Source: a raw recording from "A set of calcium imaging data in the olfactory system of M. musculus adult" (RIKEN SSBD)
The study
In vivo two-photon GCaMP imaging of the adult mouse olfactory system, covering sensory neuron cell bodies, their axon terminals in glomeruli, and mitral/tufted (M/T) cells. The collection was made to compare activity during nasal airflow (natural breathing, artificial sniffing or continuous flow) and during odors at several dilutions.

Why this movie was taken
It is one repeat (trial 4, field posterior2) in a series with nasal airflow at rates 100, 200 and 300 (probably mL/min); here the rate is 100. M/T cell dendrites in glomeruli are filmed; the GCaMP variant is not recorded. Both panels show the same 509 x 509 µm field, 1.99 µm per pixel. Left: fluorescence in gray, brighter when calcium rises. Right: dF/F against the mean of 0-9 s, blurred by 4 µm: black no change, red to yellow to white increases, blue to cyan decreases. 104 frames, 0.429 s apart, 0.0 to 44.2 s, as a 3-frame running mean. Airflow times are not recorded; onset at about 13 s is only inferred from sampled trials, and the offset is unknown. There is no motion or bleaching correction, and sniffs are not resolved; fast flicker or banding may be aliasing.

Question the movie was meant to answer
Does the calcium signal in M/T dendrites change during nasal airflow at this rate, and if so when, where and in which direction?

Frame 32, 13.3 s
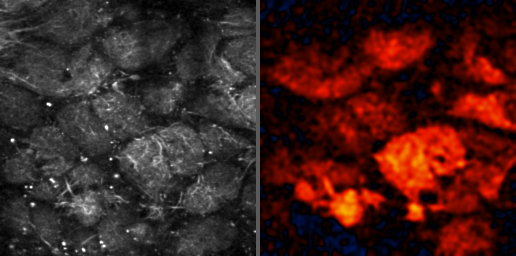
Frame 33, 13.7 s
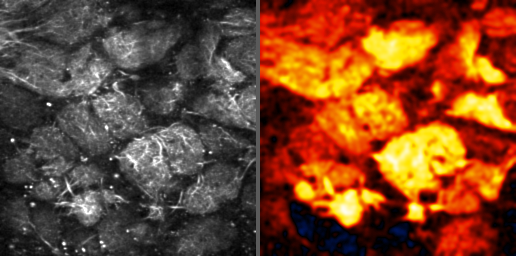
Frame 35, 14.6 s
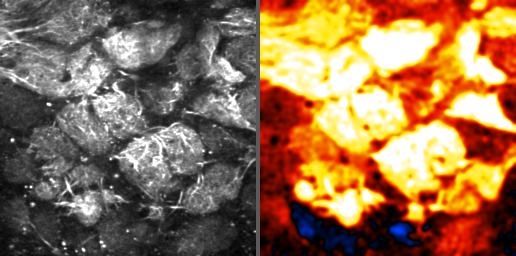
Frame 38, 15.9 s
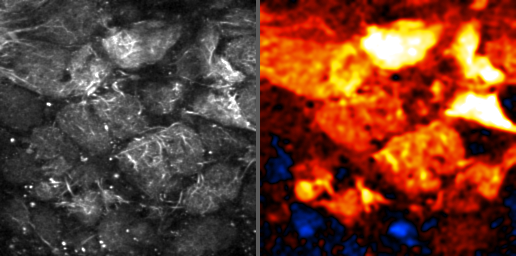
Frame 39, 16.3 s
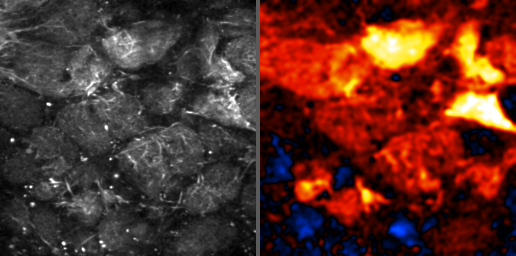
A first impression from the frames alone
A glomerulus is suppressed at flow onset, escapes during flow, then bursts at the probable offset. M/T dendrites here fall below baseline from about 13.3-13.7 s, return to baseline near 19-20 s while other glomeruli are still driven, then climb from 23.2 s to about 80% at 25.3 s and fade by about 35 s. The notes report the same burst in three other repeats at this rate, so it is probably locked to the stimulus. The early escape matters: if suppression has already ended, simple release from a still-present inhibition at offset is a weaker explanation. Inhibition and excitation could have come into balance before the burst, or sensory neurons may respond to the end of flow. From other work, M/T suppression during odors was nearly always matched by reduced glutamate input (PMC8059884), so the burst may be a rebound in input rather than a bulbar computation.

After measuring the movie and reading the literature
One smell relay bursts when nasal airflow stops
In six of six recordings of one mouse field, the same single smell-relay station in the brain dimmed while nasal airflow drove its neighbours and then lit up strongly as the neighbours' responses collapsed; why it does so was not tested.

In 6 of 6 movies of this field, one compact glomerulus dims early in nasal airflow and bursts as the rest of the field falls silent. The cause is untested: flow timing, breathing and sensory terminals were not recorded in these files.

In the main movie most mitral/tufted dendrites light up near 13 s and fall just after 23 s. The lower-left glomerulus instead sinks about 18% below baseline, crosses back at 18.9 s while a bright neighbour is still near +150%, then bursts to about +145% at 25.3 s and fades by about 35 s. It is the strongest after-flow tile of 225 in every movie.

Could processing have made it? The three-frame mean blurs timing by about a frame but cannot create a burst lasting seconds. Drift, duplicates and saturation do not explain it, and an ROI redrawn for each movie finds the same burst. The unknown black level makes its size uncertain (+105% to +145%), and light from excited neighbours may hide the start of suppression, which is clear only at 14.2-14.6 s in five of six movies.

The mid-flow escape is narrower than first read: 4 of 4 trials at rate 100, 0 of 2 at rates 200 and 300, where the core is still 12-14% below baseline when it bursts. An end to suppression is therefore not required for the burst, and release from inhibition cannot be dismissed on that ground.

Simple rebound is not supported either. Peaks are +139 to +151% after escape, +134% at 200 and +86% at 300 after sustained suppression, though the smaller burst rests on one trial and the after-flow area at 200 equals that at 100. Inhibition that follows field activity is my leading but weak choice: escape occurs where field drive adapts most, but the opposite course of core and field is only a slow trend and vanishes in frame-to-frame changes. A second suppressed territory never bursts this way. Lowered and then returning sensory input explains almost as much.

The kind of event is known. The nearest paper I opened, PMC3578271, shows OFF responses and post-inhibition rebound in juxtaglomerular neurons after odour. What remains new is airflow, a whole M/T glomerulus, and escape at the lowest rate only. The probable source paper (Iwata 2017) and Wu 2017 on airflow could not be read, so it may already be published. With one glomerulus, apparently in one mouse, this is a reliable observation of modest reach.

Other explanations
1. Sensory-neuron cause (about 38%): flow lowers tonic input to this glomerulus (washed-out odour or a flow-suppressed receptor type) and input returns or overshoots afterwards. For: in PMC8059884 M/T suppression was nearly always accompanied by reduced glutamate, with dips ascribed to clean-air inhalation; the slow tail (half-decay about 2.6 s after peak against a sub-second neighbour fall) suggests continuing drive. At rate 300 (one trial) the burst is later and smaller. Rise of 10% above the late-flow level is at 23.1-23.4 s at rate 100 (4 trials), 23.6 s at 200, 23.9 s at 300, while the right neighbour's half-fall stays at 23.7-24.0 s. These shifts are only 1-2 frames in data smoothed over three frames. Against: washout alone does not explain the escape during flow at rate 100.
2. Fixed-delay late response to onset (about 8%): the neighbours' fall is at the same time in every movie, so only one duration was sampled and this is not excluded. Against it: coincidence with the field-wide fall in 6 of 6, and weaker later rises elsewhere.
3. Breathing or sniff change at flow end (about 7%): not testable without breathing traces; the spatial restriction argues against a general sniff burst.
4. Artefact (about 2%): see drift, puncta, saturation and redrawn-ROI checks. Spill-over does distort the apparent start of suppression.

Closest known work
Nearest, opened: PMC3578271 (passages). Mouse juxtaglomerular neurons show OFF calcium responses that follow odour offset when duration is varied, and 4 of 7 odour-inhibited cells fired above the prestimulus rate after odour ended. Same: suppression, then excess at offset. Left as new: airflow instead of odour, M/T dendrites of a whole glomerulus, and escape at the lowest flow rate only.
PMC8059884 (opened passages): M/T suppression nearly always accompanied by reduced glutamate; clean-air dips. Differs: odours; no offset burst in the passages read.
PMC13116878 (opened passages): cites Iwata 2017 for airflow responses in about 50% of glomeruli (sensory axons) and 80% (mitral dendrites). No offset burst in the passages read.
PMC6397952 (opened passages): M/T cells selective for odour decrements, likened to OFF cells. Differs: odour, spikes.
PMC12506969 (opened passages): airflow discrimination and bulbar inhibition; no offset burst in the passages read.
PMC3610170 (opened passages): sniff bursts at odour offset can give apparent responses.
PMC6596515 (Wu 2017, airflow in the bulb): attempted, not available.

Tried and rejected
Drift, duplicates, overall saturation; focus from puncta and pattern; spill-over by eroded core and surround subtraction; spontaneous bursts; uniqueness by tiling; saturation in the burst, misplacement of the ROI, unknown black level and latency threshold.
Went against the reading: frame-difference correlation near zero, positive peak-versus-late-level correlation, and after-flow area at rate 200 (6.5) equal to rate 100 (6.4-6.9), so no rate effect on burst size between 100 and 200; only the one rate-300 trial is clearly smaller (4.6). In the whole-trial display the rate-200 core baseline is also lower (0.142 and 0.145 at 200 and 300 against 0.156-0.161), so small amplitude comparisons across rates are unsafe. With a per-movie ROI, late-flow suppression at 300 is only -5%, against -14% in the fixed core, because that larger ROI takes in driven surround or the core size depends on placement. Puncta rose by a median 15-34% during early flow and so do not test focus then. Movies 200_2 and 300_1 were not opened (limit of five).

